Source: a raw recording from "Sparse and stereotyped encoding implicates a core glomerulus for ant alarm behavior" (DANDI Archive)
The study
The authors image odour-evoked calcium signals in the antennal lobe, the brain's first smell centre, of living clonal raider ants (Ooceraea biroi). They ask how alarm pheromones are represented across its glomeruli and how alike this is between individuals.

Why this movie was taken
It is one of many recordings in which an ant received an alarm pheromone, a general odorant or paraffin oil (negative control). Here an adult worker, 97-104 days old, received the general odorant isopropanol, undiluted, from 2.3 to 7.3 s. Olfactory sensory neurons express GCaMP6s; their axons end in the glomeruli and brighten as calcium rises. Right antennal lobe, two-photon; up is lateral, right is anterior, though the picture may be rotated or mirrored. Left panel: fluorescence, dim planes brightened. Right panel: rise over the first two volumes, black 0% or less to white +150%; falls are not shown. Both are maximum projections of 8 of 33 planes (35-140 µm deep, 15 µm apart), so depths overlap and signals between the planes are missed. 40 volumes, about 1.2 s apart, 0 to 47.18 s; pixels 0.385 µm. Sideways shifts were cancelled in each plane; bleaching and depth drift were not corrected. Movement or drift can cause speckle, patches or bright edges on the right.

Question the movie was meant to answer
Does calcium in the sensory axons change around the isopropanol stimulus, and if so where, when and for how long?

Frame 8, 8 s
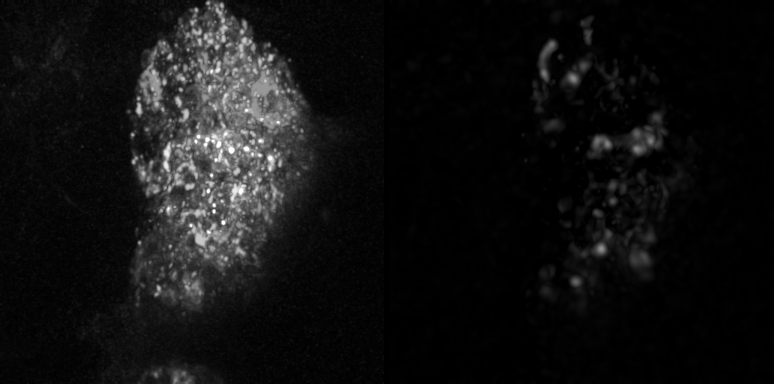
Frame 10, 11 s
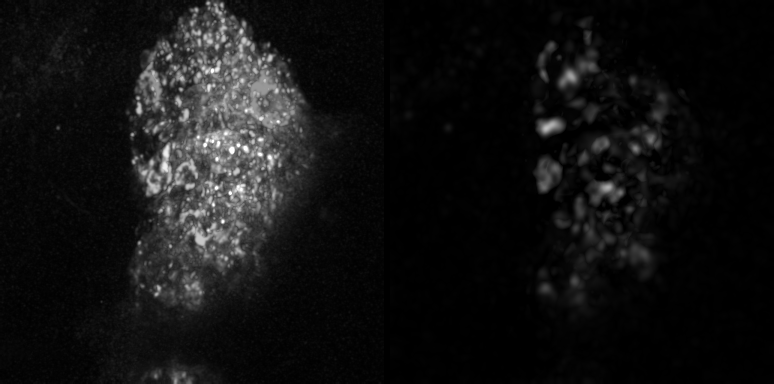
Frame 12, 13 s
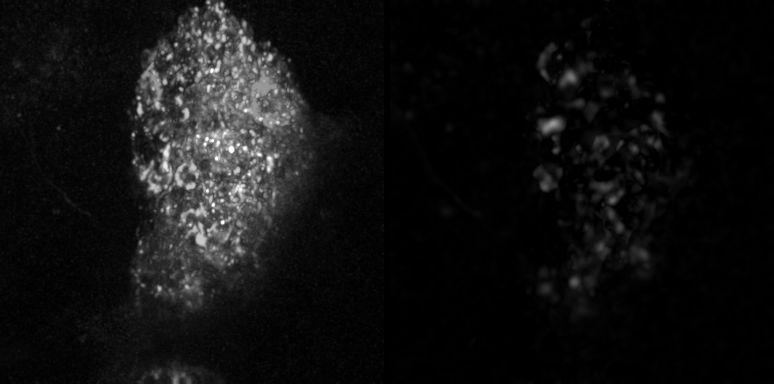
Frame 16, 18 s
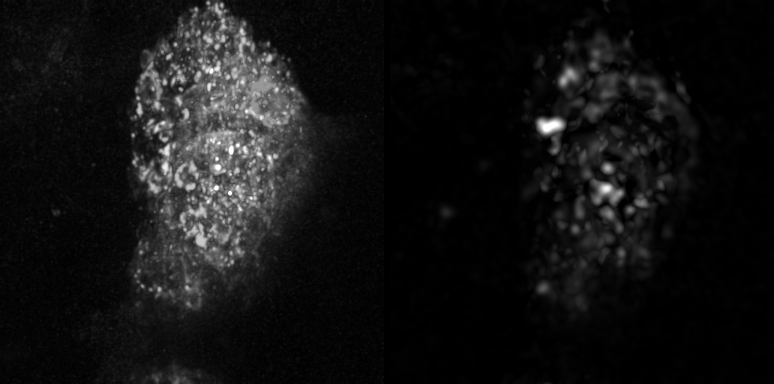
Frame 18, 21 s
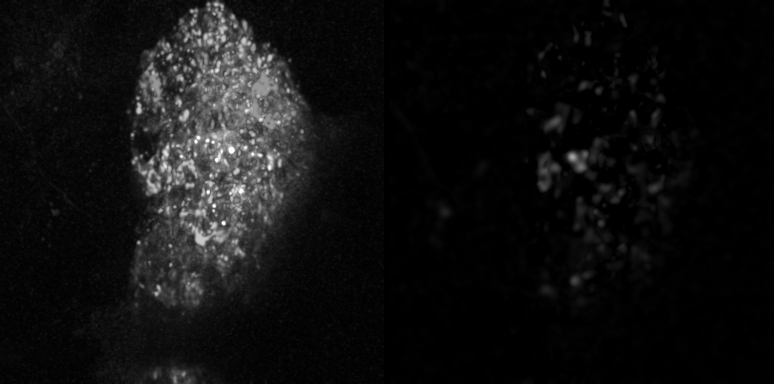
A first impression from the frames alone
Sensory terminals that switch on after isopropanol and stay bright to the end. Seen: the spot is not obvious before 8 s, faint at 8 s, intense at 11 s, strongest at 18-19 and 25-27 s, and still clear at 47 s. It outlasts every other rise. It stays dark at 6-7 s although the axon pattern at 7 s resembles that at 11 s, so depth alone does not easily explain its onset. Known: GCaMP6s normally dims within seconds once calcium clears, so about 36 s of signal implies continued firing, very slow clearance or an altered tissue position. Inference: one receptor type may have entered a sustained after-discharge or off-response, with movement modulating how much is seen. A lasting local displacement of a bright structure remains a serious rival.

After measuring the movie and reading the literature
Smell terminals light after the odour and stay
In one recording of one ant, a small cluster of smell-neuron endings began to glow about two to three seconds after a five-second puff of isopropanol stopped and was still brighter than before at the end of the 47 seconds; brain movement explains most of its ups and downs but probably not its switching on, and whether the isopropanol caused it is untested.

What could not be tested comes first: this is one spot in one trial of one ant. No paraffin-oil or repeat isopropanol trial was available, nor raw planes, so cause and mechanism are open. The spot appeared in 0 of 5 other movies, including 0 of 2 from the same ant.

Sensory axons in the antennal lobe should brighten when their receptor meets an odour and fade when it leaves. This spot did otherwise. Relative to its surround it sat at 0.57-0.63 in 8 of 8 volumes up to 8.5 s and above that in 32 of 32 volumes from 9.7 s. Scanning the lobe for any spot-sized place with such a clean step found this one only, and sham splits at frames 12-24 found none.

Movement is a large part of what the first reader saw. After onset, a depth measure from texture far from the spot explains most of its ups and downs (r about -0.9), so the peaks at 18-19 and 25-27 s are mainly depth states, not bursts. Depth does not explain the onset. In 32 of 32 pairs of volumes with matching local texture the spot was brighter afterwards, median 1.65-fold; matched pairs within the early period differed by at most 1.13-fold. A neighbouring patch stepped up in the same volume and decayed slowly.

Some results weaken the case. Several matched pairs rise only 11-20%. Late persistence rests mostly on looser matches: 1.5-fold at 47 s but 1.2-fold at 38-39, 45-46 s volumes. No decay constant could be fitted, the spot's internal texture changed at onset, and an additive depth model missed it. The projection of 8 of 33 planes, scanned at different moments, could in principle produce the step if tissue moved only at the spot's plane; I give that about 13%. Bleaching runs the wrong way, and the step is in raw-like fluorescence as well as dF/F.

Timing is suggestive. Other foci rose 2.5 s after listed odour onset; the same lag after odour end predicts 9.8 s, as observed. That fits an OFF response but does not exclude slow ON, lingering vapour or spontaneous activity. Delayed lasting foci also follow heptanol, at a different place, in 2 of 2 same-ant trials, so slow, lasting rises seem ordinary in this dataset.

Off and prolonged responses in receptor axons are known in flies (PMC5960692), and OFF receptor neurons in cockroaches (PMC6208657). The source paper could not be opened; the companion pools late volumes into its peak. I judge this a probably genuine, unreplicated ant example of a known kind of response; 'sustained after-discharge' is not shown.

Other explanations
1) Displacement of an already bright structure into a sampled plane (about 13%). For: planes 15 um apart, scanned at different moments within a volume; strong depth dependence after onset; within-spot texture r 0.43 at onset. Against: matched surroundings in 32 of 32 pairs, and 8 of 8 earlier volumes lack it, including frames 1 and 7 from the favourable depth state. Raw planes would settle it; not available here.
2) Slow ON response or vapour lingering on antenna or tubing (about 35%, inside the real class). For: the companion paper takes its peak over frames 9-14; delayed foci also follow heptanol. Against: other foci in this trial rose at frame 5.
3) Spontaneous activity, or antenna or air-flow events unrelated to odour identity (about 20-25%). For: single trial, no paraffin oil. Against: two neighbouring structures start together near the expected odour end, and the spot does not switch on in two other trials with the same valve sequence.
4) Bleaching, saturation or display scaling (under 3%): the lobe dims (98 to 87), the opposite direction, and the step is in the left panel before dF/F.

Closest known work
Nearest: PMC5960692 (opened in passages): Drosophila receptor-neuron axons show on, off and prolonged calcium responses, with post-odour patterns unlike odour patterns. Same: cell compartment, method, kind of response. Differs: fly, 10 s odours, several-second scale, replicated. What is left as new: a single ant example with elevation for over 30 s.
PMC6208657 (opened in passages): cockroach OFF receptor neurons excited by falling odour concentration. Differs: electrophysiology, lemon oil, slow ramps.
PMC11265976 (opened): same ant line and method; isopropanol responses broad in young, much weaker in old ants. Differs: other animals, 3% and 48% odours, no delayed class in passages read.
PMC3499765 (opened in passages): fly sensory-neuron dynamics depend on receptor type; no tens-of-seconds after-response in passages read.
PMC13733831 (opened, text almost empty): spontaneous activity in the developing ant olfactory system; not comparable.

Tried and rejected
Additive depth regression recovered the companion patch but missed the spot, because depth multiplies the spot's brightness; this is a result against an easy reading, and its negatives in other movies are weak. An exponential decay fit could not bound a time constant. Whole-lobe separation scan with sham splits was run as a specificity test and supported the spot; most of its hits in other movies are marginal. Glomerulus matching between ants is not secure from projections. The dot at y 192, x 290 in both same-ant heptanol movies lies elsewhere and is not a repeat of the spot, though it is a delayed lasting rise. Frames 16, 17 and 23, at a depth with no pre-stimulus counterpart, were not used as evidence for a calcium rise.

